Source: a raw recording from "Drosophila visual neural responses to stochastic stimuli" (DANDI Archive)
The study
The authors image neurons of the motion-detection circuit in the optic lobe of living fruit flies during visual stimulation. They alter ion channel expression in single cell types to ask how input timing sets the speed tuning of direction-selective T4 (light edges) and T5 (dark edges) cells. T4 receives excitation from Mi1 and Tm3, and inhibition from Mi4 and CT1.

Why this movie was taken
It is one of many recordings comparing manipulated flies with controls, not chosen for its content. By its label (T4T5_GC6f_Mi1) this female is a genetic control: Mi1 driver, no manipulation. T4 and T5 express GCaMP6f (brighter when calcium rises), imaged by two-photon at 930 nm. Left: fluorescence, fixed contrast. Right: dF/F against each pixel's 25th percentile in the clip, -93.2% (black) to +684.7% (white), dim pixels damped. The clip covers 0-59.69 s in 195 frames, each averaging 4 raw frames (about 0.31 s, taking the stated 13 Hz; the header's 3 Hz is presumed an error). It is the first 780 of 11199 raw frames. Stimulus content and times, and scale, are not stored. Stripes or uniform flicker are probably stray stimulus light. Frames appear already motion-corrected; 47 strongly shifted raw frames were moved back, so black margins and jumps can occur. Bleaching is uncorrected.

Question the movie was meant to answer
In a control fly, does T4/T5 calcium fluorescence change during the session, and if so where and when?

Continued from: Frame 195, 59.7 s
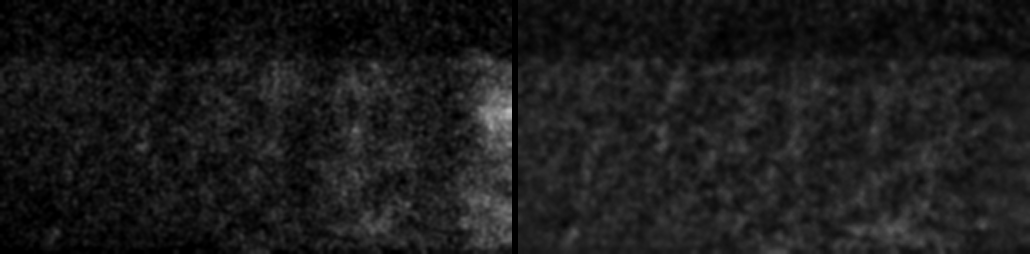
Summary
T4 and T5 neurons compute the direction of moving light and dark edges, respectively. Calcium entry during depolarisation brightens their GCaMP6f. From other work, each preferred direction has its own lobula plate layer (PMC5582866), so a moving edge should light one layer, column by column.

This control fly shows that kind of response. Four sweeps of calcium pass along the labelled bands, at 11.7 to 13.8, 24.0 to 25.5, 32.6 to 34.8 and 44.9 to 46.8 s. The first two travel one way and the last two the opposite way, each crossing the field in about 1.5 to 2 s. Each place stays bright for only about 0.3 to 0.6 s. The first sweep of each direction is strong (about 260 to 400% mean dF/F at mid-field in the leading bands) and the second weaker. Numbering the bands from the side away from the densely labelled tissue, bands 1 and 3 lead the first sweep and bands 2 and 4 lead both reverse sweeps. The second sweep is mostly in band 1. Between sweeps the population stays near rest. Oblique fibres beside the bands brighten modestly near 14.5, 32, 37 and 58 s.

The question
Yes. T4/T5 fluorescence changes strongly, in the bands and at the four times above, and the changes are best read as calcium responses. Brain movement is a poor explanation, for three reasons. The resting texture outside the active patches usually matches quiet frames, with slightly lower matches in parts of the last two sweeps. The active bands differ with the direction of travel. Other flies of the dataset respond at nearly the same times: all five near 12 and 33 s, most near 24 and 46 s. A shared visual stimulus is therefore likely, although its content is not recorded. The empty margins usually lie at the end opposite the bright patch, so they may come from frame alignment. Slow brightening and dimming of the dense tissue follow its sideways position, apart from a modest rise during the strong sweeps.

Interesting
1. Neighbouring bands take turns when the direction of spread reverses. This is probably direction-selective layering, and I am fairly sure of the alternation. The layer names are a guess. Two bands per direction could mean diagonal motion, which activates two layers (PMC5047565), or layers sharing some drive. Logged edges in eight directions would decide.

2. The second sweep in each direction is weaker by about half. It could be the other edge polarity, so T4 in one and T5 in the other, or a different contrast, speed or adaptation; confidence is low. Separate T4 and T5 drivers with the same edges would test it.

3. The arc and oblique fibres light only briefly. They may be axons or cell-body fibres in the second optic chiasm, since T4 and T5 send both there (PMC6797552), and the dense tissue may be their cell bodies. I am moderately unsure. A z-stack with membrane and nuclear markers would decide, and a calcium-insensitive reference would settle what remains of movement.

